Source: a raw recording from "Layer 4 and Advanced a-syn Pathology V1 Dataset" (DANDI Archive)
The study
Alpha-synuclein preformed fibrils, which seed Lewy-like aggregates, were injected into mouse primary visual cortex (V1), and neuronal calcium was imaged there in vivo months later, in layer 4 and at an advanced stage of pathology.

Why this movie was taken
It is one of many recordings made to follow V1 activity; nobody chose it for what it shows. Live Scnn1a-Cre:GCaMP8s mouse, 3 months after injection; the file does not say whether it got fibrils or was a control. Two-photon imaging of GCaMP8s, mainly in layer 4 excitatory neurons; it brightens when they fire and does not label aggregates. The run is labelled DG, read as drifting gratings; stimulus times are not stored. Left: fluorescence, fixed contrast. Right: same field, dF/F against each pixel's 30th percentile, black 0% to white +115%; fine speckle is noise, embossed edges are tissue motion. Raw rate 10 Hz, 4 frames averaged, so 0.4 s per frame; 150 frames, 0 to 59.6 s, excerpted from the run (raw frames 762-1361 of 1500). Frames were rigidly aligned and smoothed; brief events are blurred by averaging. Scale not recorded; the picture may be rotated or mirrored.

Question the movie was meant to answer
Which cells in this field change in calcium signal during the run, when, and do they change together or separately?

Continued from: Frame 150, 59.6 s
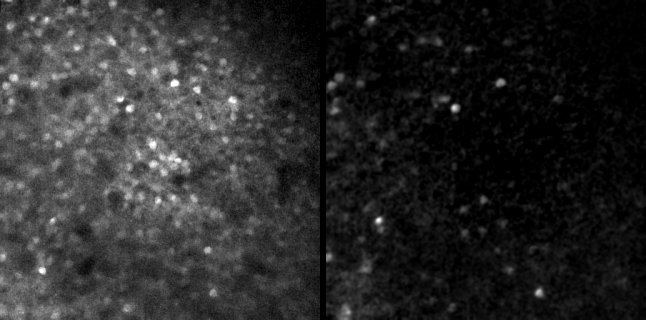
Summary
Layer 4 excitatory neurons combine thalamic and recurrent input. Their spikes admit calcium, which GCaMP8s reports, while inhibition probably keeps the active set small. Activity moved between scattered sets of cells throughout the minute. Four separated neurons were strongly active at 0.0 s and were largely replaced within seconds. Neighbours in the central cluster became active nearly together at 8.8-10.0 s, then went quiet partly together and partly at different rates by 12.0 s. A right-flank group peaked at 14.4-15.2 s, and one cluster neuron dominated from 18.4 to 22.0 s. Almost everything was quiet at 25.2-26.0 s. Cluster sites then fired for many seconds (28.8-42 s), continuing through the deepest neuropil lull at 33.2-34.0 s. They were followed by upper-left cells (from 41.6 s), including a corner neuron near the display ceiling for about 12 s, a volley with staggered bursts (46.4-48.8 s), a renewed gap-cell bout (from 53.2 s) and left-side recruitment (57.6-59.6 s). Neuropil, probably synaptic and dendritic activity, rose and fell over wide areas, sometimes alongside recruitment. Many somata faded over seconds, slower than GCaMP8s clearance, so their spiking probably tapered.

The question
The movie answers this partly. It shows well which bright somata changed and roughly when, and that they did so mostly separately, with occasional joint onsets. Near-joint recruitment appears at 8.8-10.0 s, and a matched distant pair at 41.6 s. Separate control appears when adjacent cells trade dominance (3.2 s) or differ (10.8 s), at 29.2 and 34.0 s, when a few cells fire amid quiet neuropil, and at 53.2-56.4 s. Order within 0.4 s is unresolved, and tissue movement or softening affects 11.6, 17.2-17.6, 21.2 and 28.4 s. Cells active most of the time could be hidden by the percentile baseline. Field-wide swings of similar size occur in a spontaneous run of the same mouse, so those seen here need not follow the gratings. Without stimulus times or treatment identity, the cause of each change, tuning and any fibril effect remain unknown.

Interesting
First, one cluster neuron, at the same position at 4.0, 18.4, 30.4 and 36.8 s, fired in repeated bouts, some lasting many seconds. A second cluster cell joined it at 4.0 s and from 28.8 s, but was silent during the bout from 18.4 s, so they share drive only at times. The first cell could prefer a recurring grating, receive strong recurrent input or be hyperexcitable; multi-second bouts in many cells of this run and three others, one of them spontaneous, make hyperexcitability a weak reading. I am confident of the long signals and fairly confident of its identity, not of the cause. Stimulus-aligned trials, dark recordings, and comparison of fibril and control mice with later aggregate staining would test this.

Second, neuropil activity was regional: it favoured the centre and right at 39.2 s and the upper left by 42.0 s. This could reflect shifting thalamic or cortical drive. At 34.4 s strongly active cells barely changed while the tissue around them brightened, so a change in light is an unlikely general cause of the swings; tilt or a small focus change remains possible, so confidence is moderate. In other mouse V1 work, stimulus-independent neuropil fluctuations are coherent over at least 200 micrometres (PMC5519560). A calcium-independent second label and axonal imaging would separate these.

Third, the thin process of the cell above the gap cell faded by 44.0 s, before its soma. Faster dendritic clearance is likely, though display saturation hides early changes in the soma and small focus shifts could hide a thin branch; confidence is moderate. Faster, higher-magnification imaging of sparsely labelled cells, with electrical recording, would test it.

